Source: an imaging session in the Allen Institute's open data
# Cells near the top of visual cortex that fire when their part of the scene is empty

Near the top of layer 2/3 in this mouse's primary visual cortex, a few neurons stand out by eye. Their neighbours are faint rings, while they are large, bright and solid. They also behave in the opposite way to most of their active neighbours. They are active while the screen is blank and stop when a pattern appears. One of them produced 597 calcium events over 1,500 presentations of moving stripes, and not one began while the stripes were on the screen.

Twenty-two such neurons were found, and they are called gap cells here because they fire in the gaps between stimuli. They made up 6% of the cells at their depth but produced 49% of the events detected there during the stripe presentations and the gaps between them, a share that their brightness probably inflates. A small patch of pattern in the right place silenced them, and so, briefly, did a flick of the eyes. What type of neuron they are remains open.

## The circuit and the experiment

Layer 2/3 of primary visual cortex receives input from layer 4 and the thalamus and sends its output to other cortical areas. Its excitatory pyramidal cells typically fire rarely, each for a particular orientation, stripe width and place in the visual field. Inhibitory interneurons pool this activity and restrain both the pyramidal cells and one another. Neurons suppressed by nearly every pattern have long been known as a small minority in the visual system, about 1–5% of cells (reviewed in Millman and colleagues, eLife, 2020).

The mouse was a female of nearly five months. Her neurons made the calcium indicator GCaMP6f under the control of the Cux2 and Camk2a genes, a combination meant to label upper-layer excitatory cells. Four sites in primary visual cortex, each 400 µm across, were imaged together about 11 times a second. Each site had an upper plane at 130–150 µm and a deeper plane at 230–248 µm. They held 521 cells, 354 upper and 167 deeper. An event here is a sharp rise in a cell's fluorescence and probably reflects a burst of spikes. A silent cell could therefore still be firing single spikes.

The mouse had no task. For ten minutes, small striped patches flashed at 81 positions, four a second with no blank between them. Then, for 56 minutes, large drifting gratings appeared for one second each, separated by 1.25 seconds of grey. There were 100 different gratings, varying in orientation, stripe width and drift rate. Patches and gratings all had 80% contrast. A final minute had no stimuli, and the screen was presumably grey. The mouse ran 91% of the time, typically near 19 cm/s, so this is mostly a picture of cortex during locomotion.

## Solid cells in the upper planes fire between stimuli

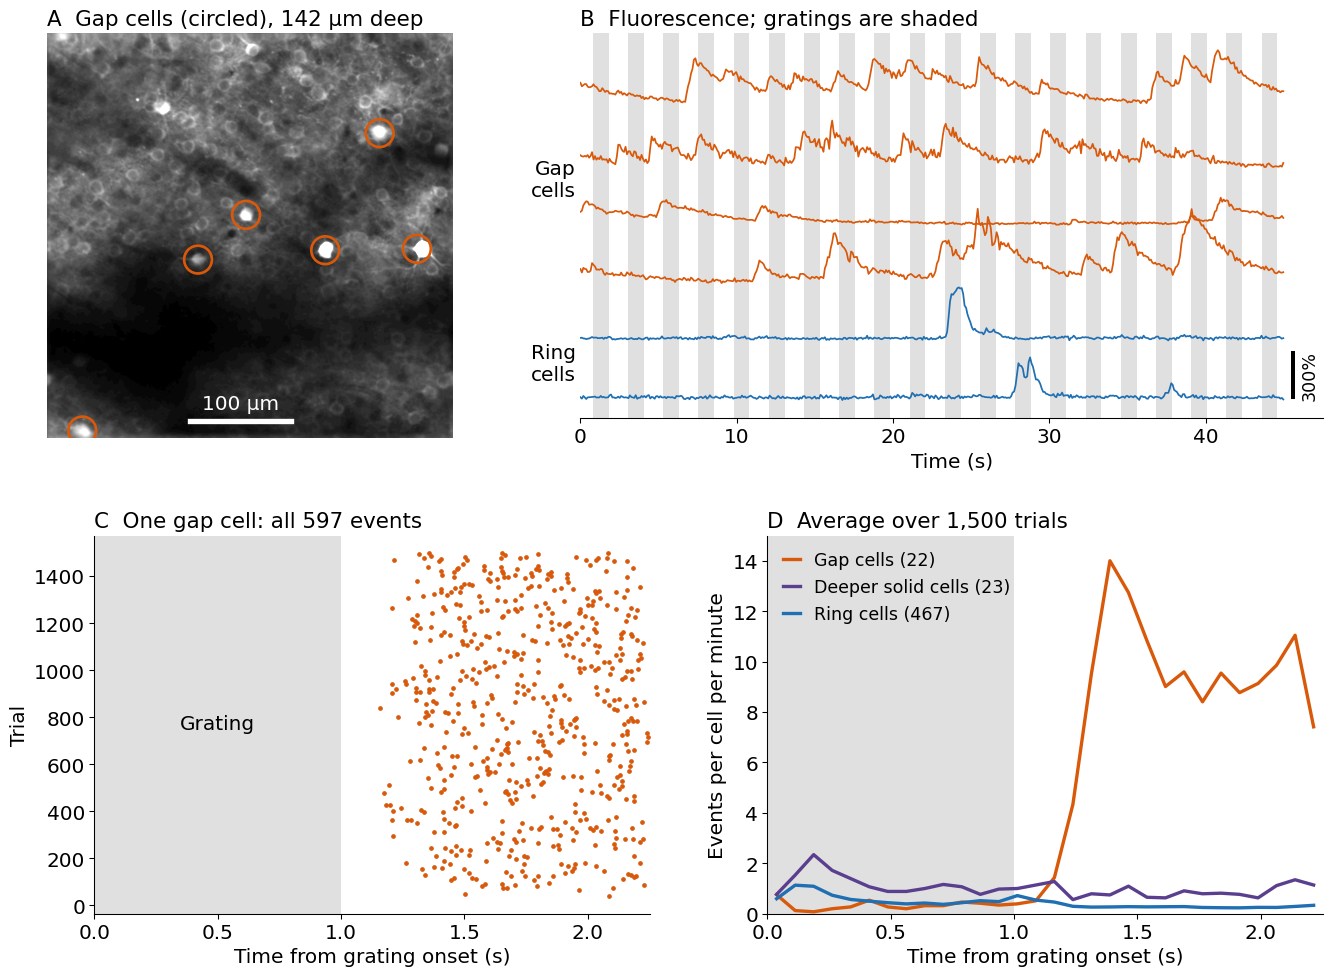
In most cells the indicator stays out of the nucleus, so the cell body looks like a ring. In 54 cells the centre was clearly brighter than the rim. These are the solid cells, and the other 467 are called ring cells.

Appearance and depth together predicted behaviour. Of 31 solid cells in the upper planes, 22 were significantly more active in the gaps than during gratings, and none showed the reverse. These 22 are the gap cells, and every site had four to six. Only 18 of the 323 upper ring cells preferred the gaps, although more than half were too quiet to show any preference. Those 18 fired at about a fifth of the gap cells' rate. In the deeper planes, just 3 of 23 solid cells preferred the gaps, while 8 preferred the gratings. Nine deeper ring cells also preferred the gaps.

Gap cells averaged 9.9 events per minute on grey and 0.30 during gratings, a fall of 97%. Individual rates on grey ranged from less than one to about 25 per minute. The fall was just as large when cells were picked on half the trials and measured on the other half. As a group they were suppressed by every one of the 100 gratings. The signal came from the cell bodies, whose fluorescence changed about ten times more than that of the surrounding mesh of axons and dendrites.

Gap cells were also larger than ring cells, about 16.5 µm across against 13.3 µm, although brightness can inflate apparent size. Their events were slower, taking about a second to fall by half against 0.3 seconds. Several had dendrites radiating from the cell body within the imaging plane.

The switch was faster in one direction than the other. New events all but ceased within the first tenth of a second of a grating, about one imaging frame. They returned about a quarter of a second after it ended. The rate overshot to roughly 14 per minute at 0.4 seconds and then settled near 9. Such prompt and unselective silencing suggests strong inhibition pooled from many differently tuned neurons. The delay in recovery may be the time that inhibition takes to fade.

## Gap cells are silenced from their own part of the visual field

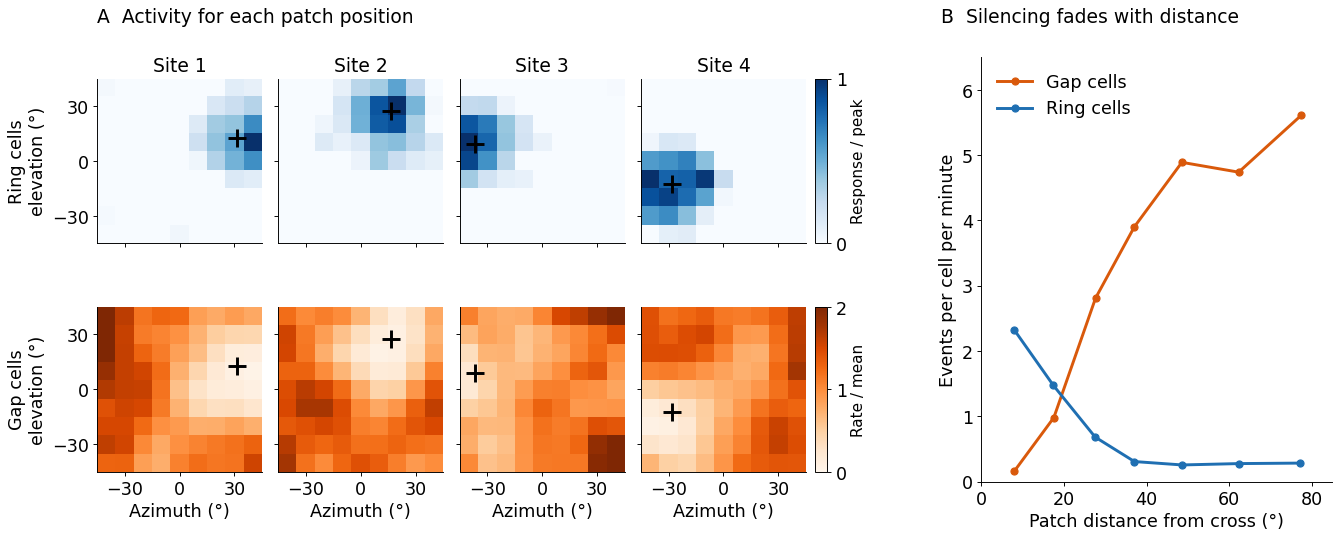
A large grating changes many things, including the animal's alertness. The small patches show that the silencing is spatially specific. The four sites looked at different parts of the screen, with centres up to about 70° apart. These centres, marked by crosses in the figure, come from the ring cells alone. Ring cells with well-defined receptive fields responded over a region about 15° wide at half height.

Gap cells fell quiet when a patch landed where their neighbours were looking. They produced 5.0 events per minute when the patch was more than 42° from the local centre and 0.72 when it was within 22°. For patches within 12°, the rate was 0.16. Fourteen of the 15 gap cells active enough to judge showed the drop, and none of 1,000 time-shifted controls came close to it. The effect was clear at three sites and weaker at the remaining one, whose gap cells fired little during the patches.

The silent zone was broad. Firing was still roughly halved by a patch 28° away, where the ring cells' extra activity had fallen to about a fifth of its peak.

The same patch therefore silenced gap cells at one site while those at another carried on. A brain-wide change in arousal cannot do that, and neither can movement of the whole brain under the microscope. The simplest mechanism is that visual input recruits nearby inhibitory cells, which then shut the gap cells down. The loss of an excitatory input that is itself suppressed by contrast would look the same in these recordings.

## Firing in the gap does not count down to the next stimulus

The gratings came with clockwork regularity, and the gap cells' average fluorescence climbed through each gap. That looks like anticipation, but the events themselves argue against it. After the early overshoot, the rate was nearly flat: 9.0 per minute in the middle of the gap and 9.7 near its end. Slowly decaying events that arrive at a steady rate add up to a ramp.

The cells also needed no rhythm. In a ten-second grey pause before the first large grating had been shown, they fired at 8.2 events per minute. In the final minute without stimuli they fired at 7.7, and 21 of the 22 took part. Their activity in the gaps is thus most probably their ordinary blank-screen activity, which each grating interrupts. A study of passively viewing mice likewise attributed cortical ramps to relaxation from the last stimulus (Science Advances, 2026; PMC13496207).

Although gap cells were switched off together, they fired almost independently once released. On average 3.6 of the 22 fired in a given gap, and 96% of gaps contained at least one event. With stimulus, running and pupil size accounted for, the gap-to-gap correlation between two cells was 0.014 within a site and 0.006 between sites. Both values are only just above chance, and close neighbours were no more alike than distant ones. The cells seem to share permission to fire, while each one's own excitability or private inputs decide the moment.

## They pause at eye movements and fire more during running

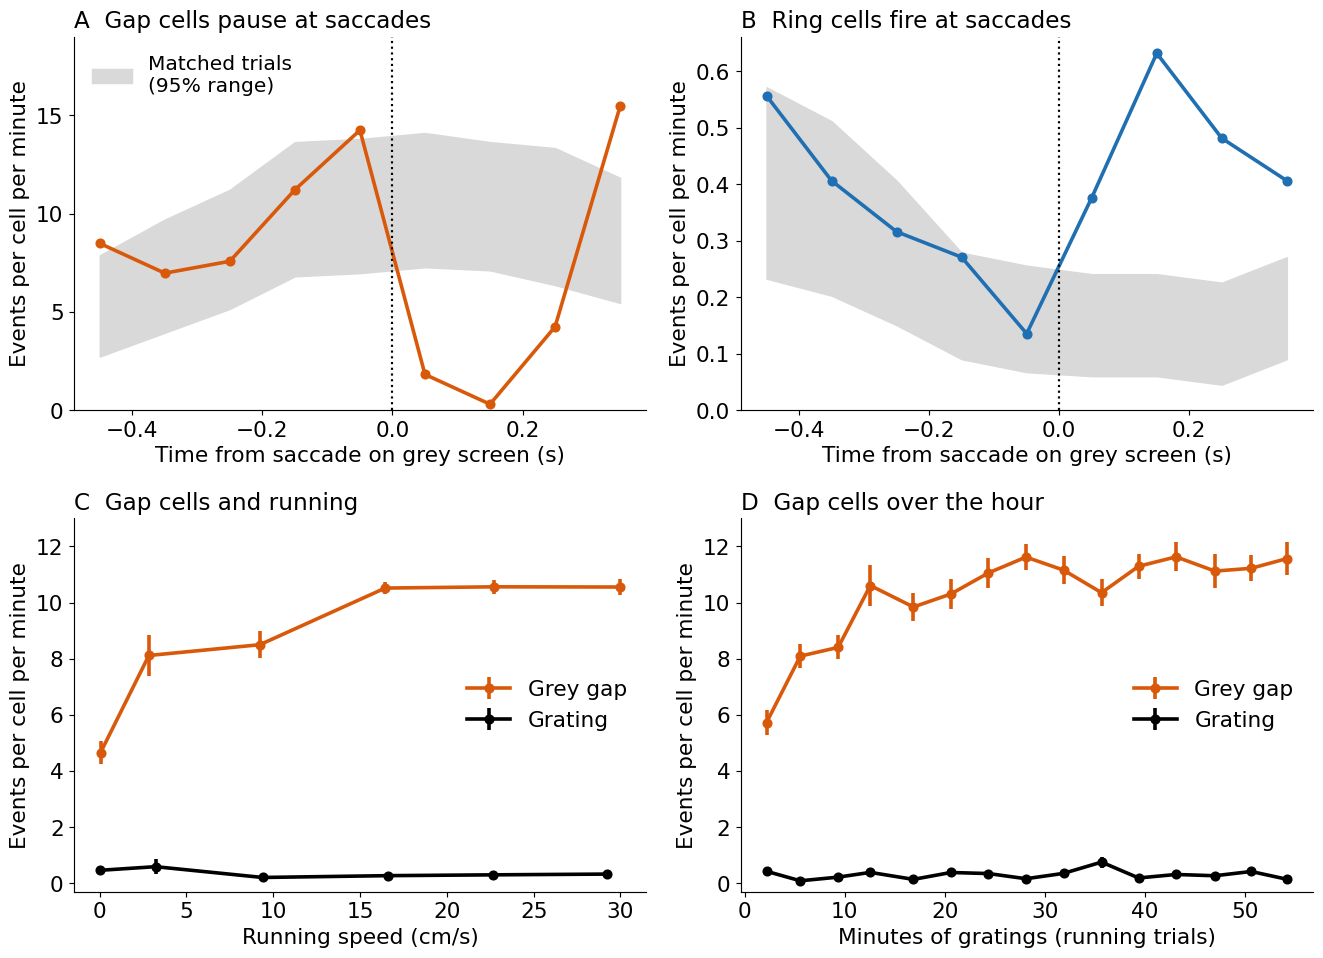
The mouse made about 90 clean saccades, or rapid eye movements, in the middle of grey gaps. For about 0.2 seconds after these, gap cells produced 80–90% fewer events than at the same moments in comparable trials. The pause appeared at all four sites and for both directions of eye movement. It did not precede the saccade, as firing 0.1 to 0.4 seconds beforehand was at its expected level. Firing was returning by 0.3 seconds, and at two sites it rebounded well above its usual rate.

Ring cells did the opposite. Leaving aside the few that preferred gaps, they produced 99 events in the first 0.3 seconds where about 28 were expected, spread over 50 cells. The surrounding tissue brightened slightly as well, so the pause was not a general dimming of the image.

Three different things, then, excited some of the ring cells and silenced the gap cells: a grating, a well-placed patch and a saccade. Other work shows that saccades on a grey screen reach mouse visual cortex through a non-visual input from the pulvinar nucleus of the thalamus (Miura and Scanziani, Nature, 2022). That input could recruit the same inhibition as a pattern does. A visual cause is also possible here, because a saccade sweeps the edges of the screen across the retina.

When the cells were free to fire, they fired more during running. In the gaps they produced 10.4 events per minute while the mouse ran and 4.3 in the 83 trials when she stood still. Nineteen of the 22 were more active during running, and the effect levelled off by about 15 cm/s. They gave no warning of movement. Across 34 running starts, their activity remained below its usual level in the preceding second and recovered once the mouse was moving. Running and arousal went together, so a neuromodulator such as acetylcholine is as plausible a cause as a motor signal.

Behaviour did not explain the silencing by gratings, even though the gratings did affect behaviour. The coarsest stripes slowed the mouse by 2.5 cm/s, intermediate ones sped her up by about 3 cm/s, and fine ones shrank her pupil's area by about 5%. Gap cells were silenced whether she sped up or slowed down and whether the pupil widened or narrowed. When she stood still, gratings still cut their rate by 90%.

## Gap firing grows over the session

In the first five minutes of gratings, gap cells produced 6.3 events per minute of grey. In the last half hour they produced 11.3 (panel D above). Both figures come from running trials, with nearly the same speed and pupil size. Nineteen of the 22 cells increased, and the rise had a time constant of roughly nine minutes. Most of the added events were small, so total calcium activity in the gaps grew less, by about 45%. The rate during gratings stayed near 0.3. Over the same period, grating-driven ring cells in the deeper planes fell from 2.8 to 1.8 events per minute, and those in the upper planes did not change reliably.

A shift of focus is an unlikely cause. The focus drifted by about 14 µm in two upper planes but only 4 µm in the other two, and event rates in the stable planes rose just as much, from 5.8 to 10.7. Resting brightness changed by a median of 7%.

One guess is that the inhibition recruited by gratings adapts and lingers less after each stimulus. In keeping with this, the share of gap events that came within about half a second of the grating's end grew from 27% to 40%. The change need not be learning. Gap-cell firing had also been rising during the patches, and the rate in the grey pause before the gratings was higher than in the earliest gaps. Part of the increase may be recovery from the first impact of large gratings.

## Ring cells differ between sites as well as with depth

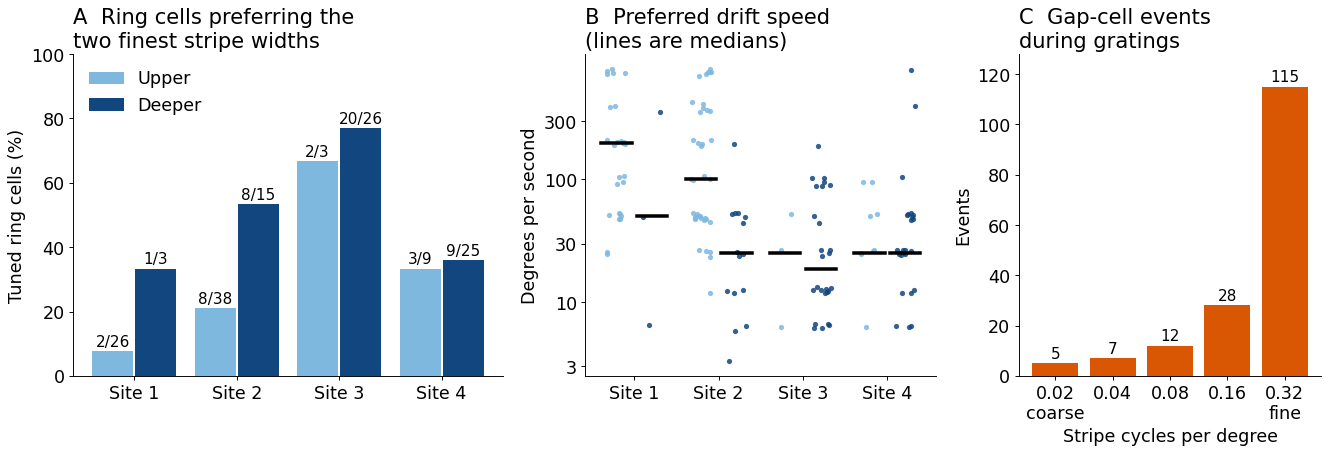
The ring cells behaved as layer 2/3 pyramidal cells usually do, with sparse and sharp selectivity. A typical reliably tuned cell reached half its best response for only 3 of the 100 gratings. The two depths differed, however. Responses distinguished among gratings in 48% of upper ring cells and 86% of deeper ones. More than half of the upper ring cells, 175 of 323, were almost silent all session, against 13 of 144 deeper ones. Some of that difference may arise because quiet cells are harder to find deeper down.

Preferences differed too. Among reliably tuned cells, 20% of the upper ones preferred the two finest stripe widths, against 55% of the deeper ones. The median preferred drift speed was about 100° per second above and 25° per second below. But most upper cells came from sites 1 and 2 and most deeper cells from sites 3 and 4, and the sites themselves differed. Fine stripes were preferred by 77% of deeper cells at site 3 and only 36% at site 4.

Within a site, the depth difference shrank to about 20 percentage points for stripe width and a factor of two to two and a half for speed. It was clear at site 2 and absent at site 4, while the other two sites each had only three reliably tuned cells at one depth. Cells at the two depths may draw on different mixtures of thalamic and layer 4 input, but position across the cortex seems to matter at least as much.

Fine stripes were the least effective at silencing gap cells. Of the 167 events that escaped during gratings, 115 came during the finest stripes and only 5 during the coarsest. Most upper ring cells preferred coarse stripes, so this would loosely fit inhibition driven by those neighbours. It could also mean simply that the finest stripes are the hardest for a mouse to see.

Similarity among ring cells depended modestly on distance. Tuning correlations averaged 0.10 for cells 25–75 µm apart, 0.045 beyond 250 µm and 0.017 between sites. Within a plane, cells with closely matched tuning also fluctuated together from trial to trial, with a correlation of 0.14 against 0.03 for all pairs. That link was not detectable in the final stimulus-free minute. A minute is too short to exclude it in cells that fire so rarely.

## What might the gap cells be?

This session shows what the cells do but cannot identify them. There are three candidates.

They may be inhibitory neurons that the genetic label caught unintentionally. Many VIP interneurons are suppressed by high-contrast gratings and favoured by running (Millman and colleagues, 2020), and their calcium signals ramp up between familiar images (Garrett and colleagues, eLife, 2020). Interneurons of the Sncg class that respond to gratings are almost exclusively inhibited, increasingly so as the grating grows (Bugeon and colleagues, Nature, 2022). Large cell bodies, radiating dendrites and slow calcium signals would suit some kinds of interneuron. Against this, the label was designed for excitatory cells.

They may be a superficial kind of pyramidal cell. The 18 upper ring cells with the same preference for gaps show that the behaviour is not confined to solid cells.

Or they may be ordinary cells altered by too much indicator. A filled nucleus is a recognised sign of GCaMP overload and goes with abnormal responses (eLife, 2022; PMC9699699). Overload could well explain the brightness and the slow events. On its own it does not readily explain a local silent zone, a pause at saccades, or why most solid cells 100 µm deeper did not prefer the gaps. Staining for inhibitory markers would be the direct test.

Whatever their type, these cells fire most when the animal is moving, the eyes are steady and their part of the scene holds no strong pattern. They need not signal emptiness as such. Faint patterns were never shown here, and VIP cells that are suppressed by strong gratings can be excited by faint ones (Millman and colleagues, 2020). If gap cells inhibit other interneurons, as VIP cells do, they could raise local sensitivity in regions where little has yet appeared and withdraw that help as soon as something strong does. That role is a guess, drawn from 22 cells in one mouse on one day.

